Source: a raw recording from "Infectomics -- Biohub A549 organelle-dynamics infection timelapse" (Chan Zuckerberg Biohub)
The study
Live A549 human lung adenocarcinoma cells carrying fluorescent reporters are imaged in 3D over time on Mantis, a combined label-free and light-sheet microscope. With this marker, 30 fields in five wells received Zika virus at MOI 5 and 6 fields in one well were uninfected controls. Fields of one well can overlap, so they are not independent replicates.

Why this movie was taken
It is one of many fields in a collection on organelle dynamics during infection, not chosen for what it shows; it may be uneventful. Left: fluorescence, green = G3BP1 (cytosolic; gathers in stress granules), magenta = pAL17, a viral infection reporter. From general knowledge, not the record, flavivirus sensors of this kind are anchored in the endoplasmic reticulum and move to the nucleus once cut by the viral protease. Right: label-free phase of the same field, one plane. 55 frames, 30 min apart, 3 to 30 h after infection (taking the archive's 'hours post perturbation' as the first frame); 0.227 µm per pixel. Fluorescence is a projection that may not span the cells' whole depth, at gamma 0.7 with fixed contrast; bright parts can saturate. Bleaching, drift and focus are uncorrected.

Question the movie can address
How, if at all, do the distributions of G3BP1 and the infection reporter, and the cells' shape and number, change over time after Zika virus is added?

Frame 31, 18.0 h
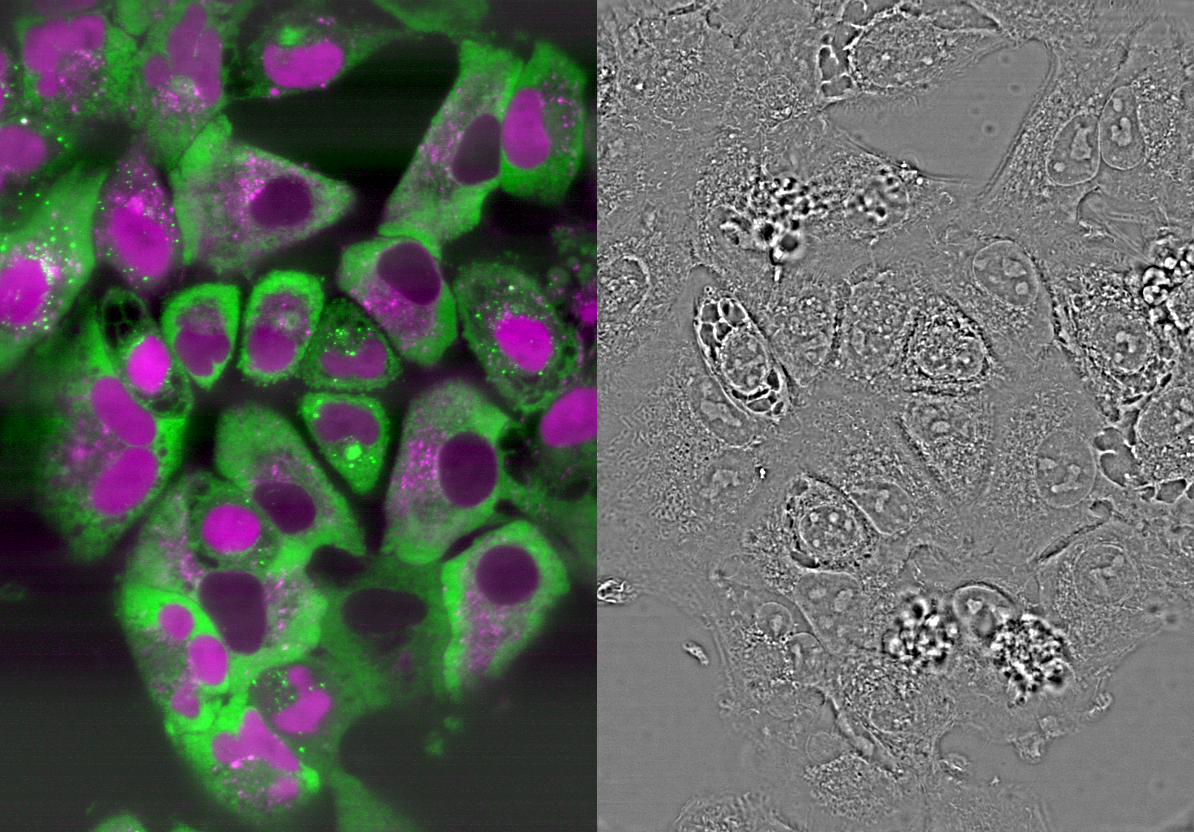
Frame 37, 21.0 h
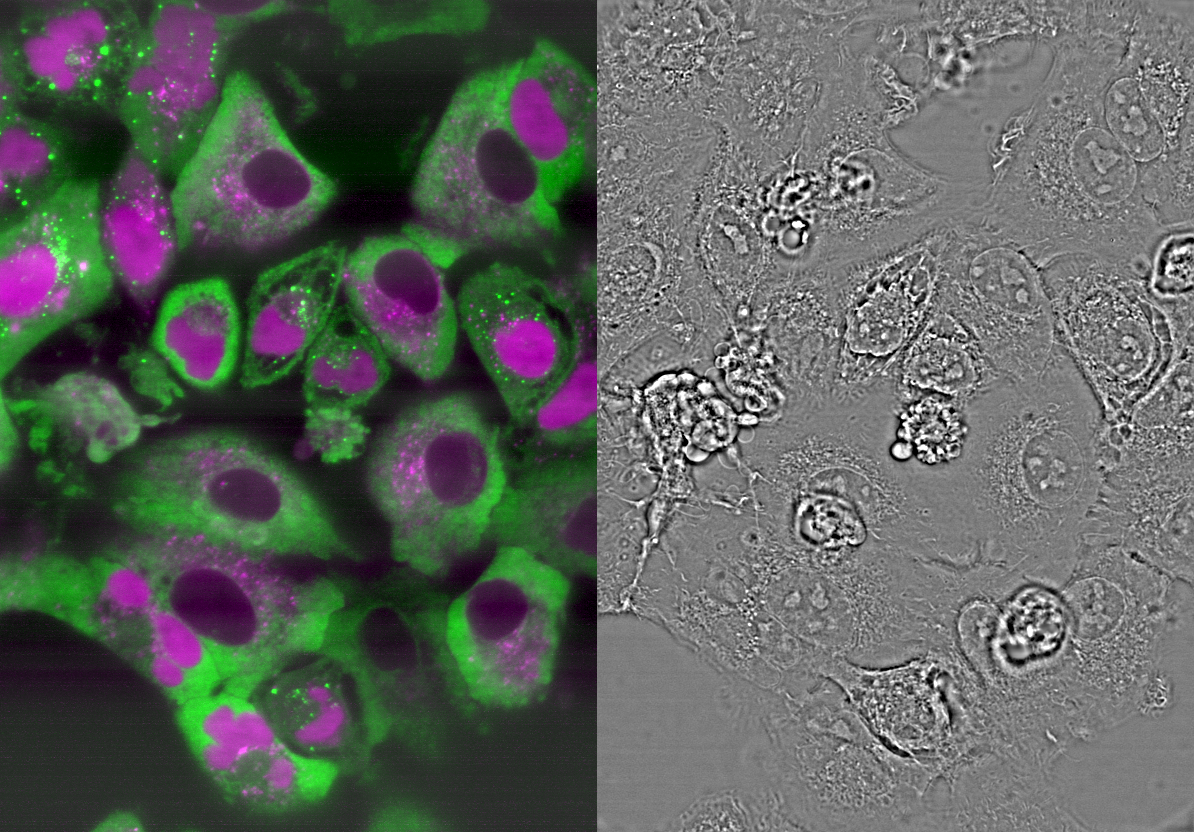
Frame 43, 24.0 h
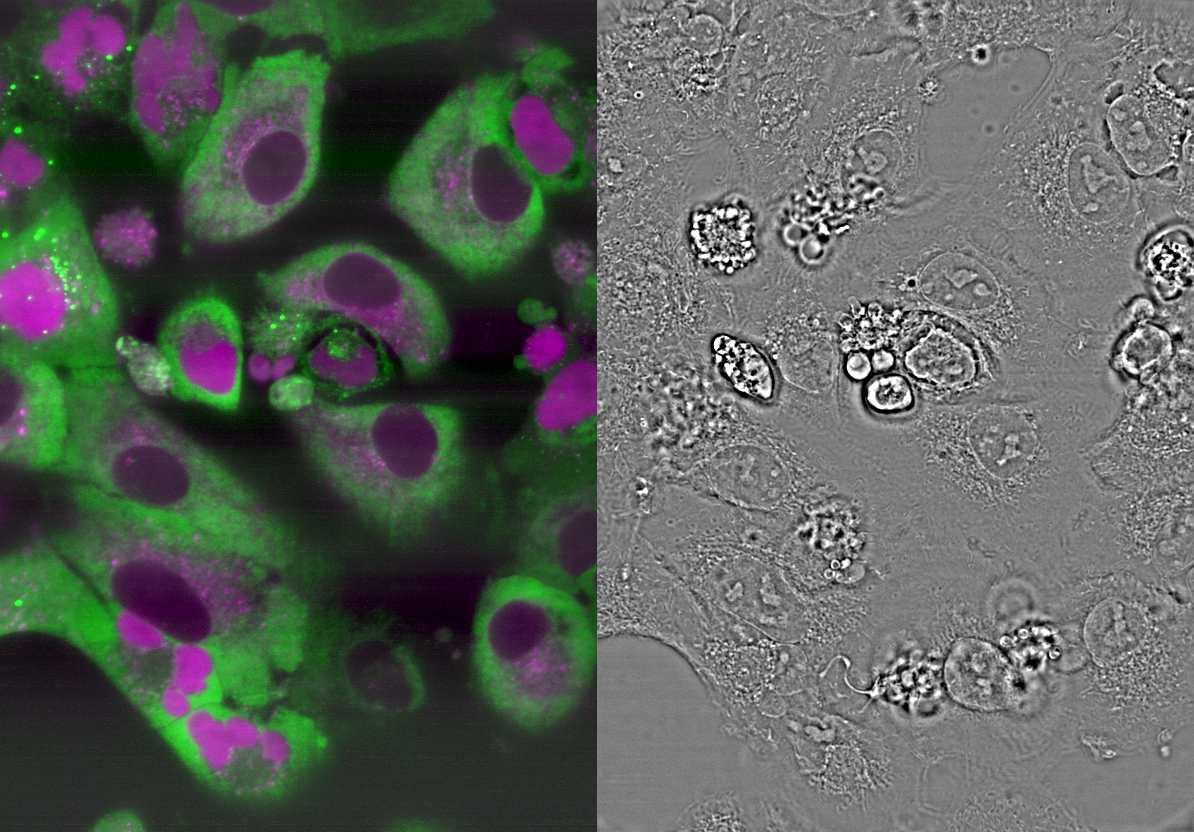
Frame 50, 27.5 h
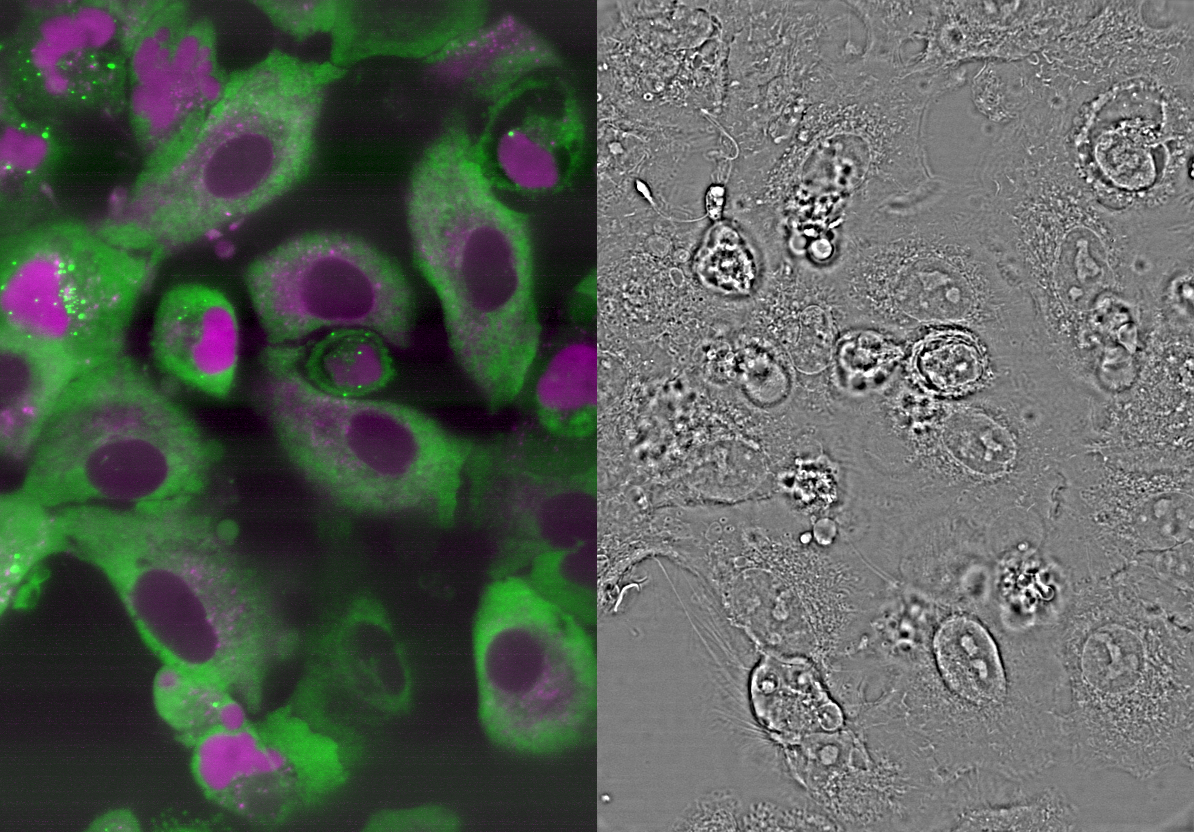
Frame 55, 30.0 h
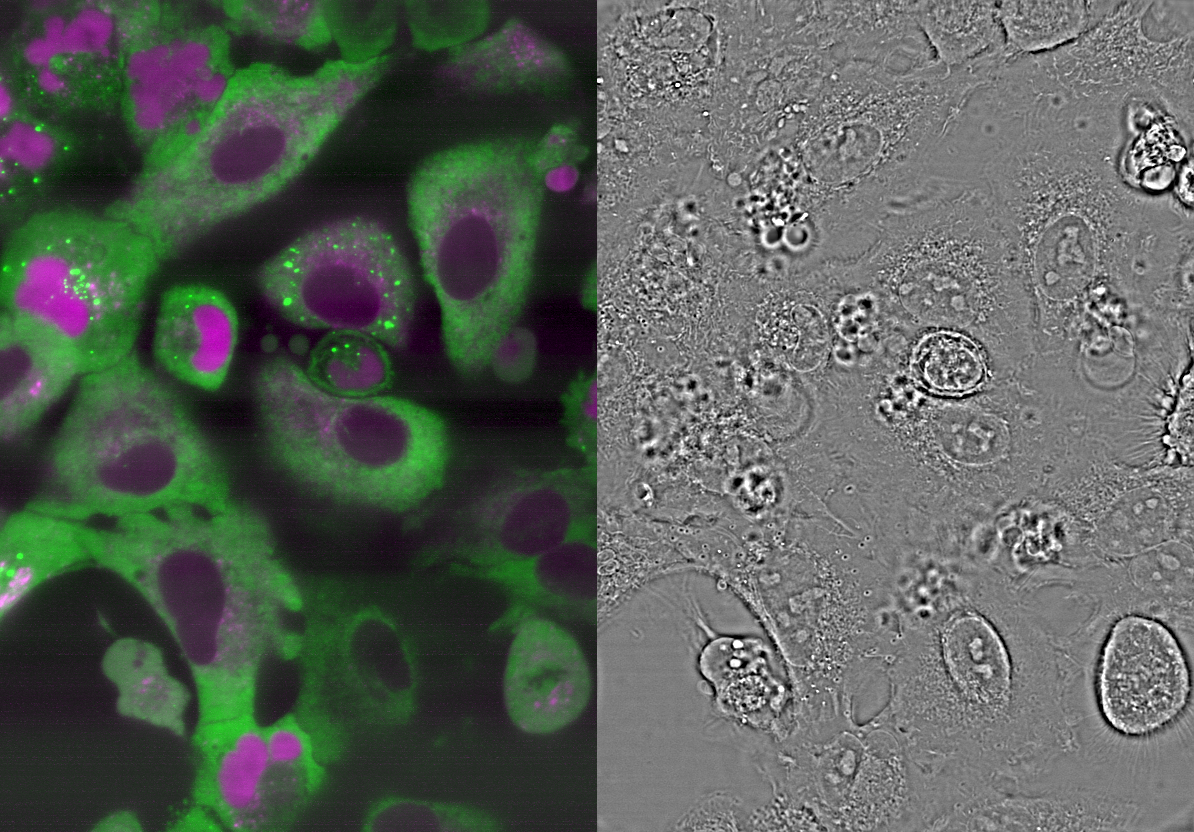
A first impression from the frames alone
Abrupt cell-wide G3BP1 condensation without visible sensor cleavage, in a cell pressed against a dying neighbour. Seen: many bright G3BP1 puncta at 30.0 h, after diffuse G3BP1 in earlier frames, with nuclear pAL17 still low. The cell has curved around the vacuolated cell and remnants since about 23.5 h. Another dark cell touching the same vacuolated cell stays diffuse. Inference: early RNA sensing before protease builds up, RNA or debris taken up from the neighbour, or an unrelated stress could each trigger it. Only one frame shows it.

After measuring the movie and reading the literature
Sudden granules in a sensor-silent cell
In the last frame of a Zika-infected culture, one cell whose infection sensor is still silent suddenly fills with stress-granule-like G3BP1 clumps; two similar bursts were seen in other infected wells and faded within about 1.5 hours, but in only one of those was the sensor clearly seen to switch on afterwards.

First, what is missing: the target cell ends the film, nothing shows that it is infected, and no stain identifies the granules or trigger. The tests that would settle this cannot be run on these movies.

The observation itself holds. In well D5 a cell with a dark nucleus gains G3BP1 condensates throughout its cytoplasm within the last 30 min: 4 green-only spots around the nucleus in frame 54, 15 in frame 55. Neighbours in that frame stay diffuse, frames are not duplicated and overall brightness does not jump. The partial-depth projection could exaggerate the suddenness but would hardly create many discrete spots. Nuclear pAL17 is flat at 32-35 units and the nucleus stays dark in the red channel. The nuclear/cytoplasmic ratio does rise, 0.66 to 0.90, because the cytoplasmic value falls.

The link to the dying neighbour is weak. The cell below shares the contact and stays diffuse, contact had lasted hours, and similar bursts occur in cells with no remnant seen pressed against them. Contact statistics were not done.

A search for sudden spot gains found candidates in 2 of 3 other infected movies, one cell each. In C5, spots go from 1 to 21 at 7 h and to 3 by 8 h; the sensor ratio climbs from 0.60 to 1.24 by 10 h, and the cell blebs. Its nuclear signal also ticks up, 43 to 50, in the burst frame. In B6, spots go from 0 to 21 at 20 h and are gone by 21.5 h, but nuclear signal had already risen from 34 to 52 and later sensor entry is not convincing. So the complete order, burst then sensor, is seen in 1 of 3 cells. Four of seven measured abrupt events came with the sensor already nuclear, the commoner order; three of those four persisted and one faded.

Two uninfected fields, from one well, gave 0 of 697 nucleus-frames with 10 or more spots, against 48 of 1377 in four infected fields; their top-scoring events were division or edges.

The best reading, about even odds, is an infection-associated stress-granule burst while protease product is below detection. Bystander granules are the main rival (PMC8976915). Granules in a minority of Zika-infected cells (PMC6613768) and transient granules in live infections with other viruses (PMC13497286) are known. No paper accompanies the record. What remains new is the order seen complete in one cell: a lead. The decisive test is to time burst against sensor entry in all 30 infected and 6 control fields, and count bursts never followed by entry.

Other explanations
1. Bystander (paracrine) granules from soluble factors released by infected cells, about 20%. For: published granules form within 10 min and vanish within 20 min of stimulus removal in uninfected bystander cells; the B6 episode without clear later sensor entry fits. Against: single cells respond while immediate neighbours stay diffuse. Untested: no virus staining.
2. Infected cell with a weak or slow sensor, about 12%. For: reporter levels differ widely between cells; the granule-bearing vacuolated neighbour has only modest nuclear pAL17. Against: the target has clear cytoplasmic sensor.
3. Contact with, or material from, the dying neighbour (the reader's option), about 8%. For: hours of contact, and the adjoining remnant changes shape between frames 54 and 55. Against: the lower neighbour touches the same cell and stays diffuse; contact lasted hours without effect; no remnant is seen pressed against the C5 or B6 cells. The contact statistics this needs were not done.
4. Unrelated stress (light, nutrients, approaching division), about 9%. For: last frame of 27 h of imaging. Against: no comparable event in two control fields, but these are one well.
5. Optical, projection or display artefact, about 1%: neighbours in the same frame are unaffected.

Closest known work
Nearest opened: PMC8976915 (passages): G3BP1 granules in uninfected bystander cells near calicivirus-infected cells, fast to assemble and dissolve. Same: sudden short-lived G3BP1 granules in marker-negative cells. Differs: other virus and cells, induced with supernatant, no single-cell follow-up into infection in the passages read.
PMC6613768 (passages): ZIKV MOI 5, Huh7, fixed at 24 h; about 10% of infected cells have stress granules; its background describes early PKR activation and granules in West Nile infection, limited later. Same: granules in a minority of Zika cells. Differs: fixed cells, no order relative to protease.
PMC13497286 (passages): live G3BP1 imaging of SFV and MHV; granules form then dissolve. Differs: other viruses, population averages, no protease sensor in the passages read.
Openings only: PMC7307175 (RNase L/PKR granules), PMC8857493 (flavivirus-driven disassembly), PMC9388085 (dsRNA foci before translation arrest), PMC11234502 (review). Oscillating stress granules in hepatitis C infection are recalled from memory, not retrieved.
Left as new: only the single-cell order of a brief G3BP1 burst before visible flavivirus-sensor entry, seen complete in one cell.

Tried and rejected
Checks returned nothing (probably too slow) and were redone as 21 and 39. The first nucleus tracker leaked into background and was replaced (12). A check, on every second frame, found the target but missed the C5 and B6 bursts: of its nucleus-frames with 10 or more spots only 1 had a dark nucleus (nucR below 45), the target, so its dark-nucleus count is a lower limit. The all-frame spot-gain search (26) recovered all three, but many lower-ranked events were division, blebbing or cell edges (32) and not every event was viewed. One of the four sensor-first events (B6, frame 17) also faded, from 16 to 7 spots within two frames (39), so transience does not cleanly separate the two groups. Contact with remnants was not scored. Two of four control fields were opened, all from one well.

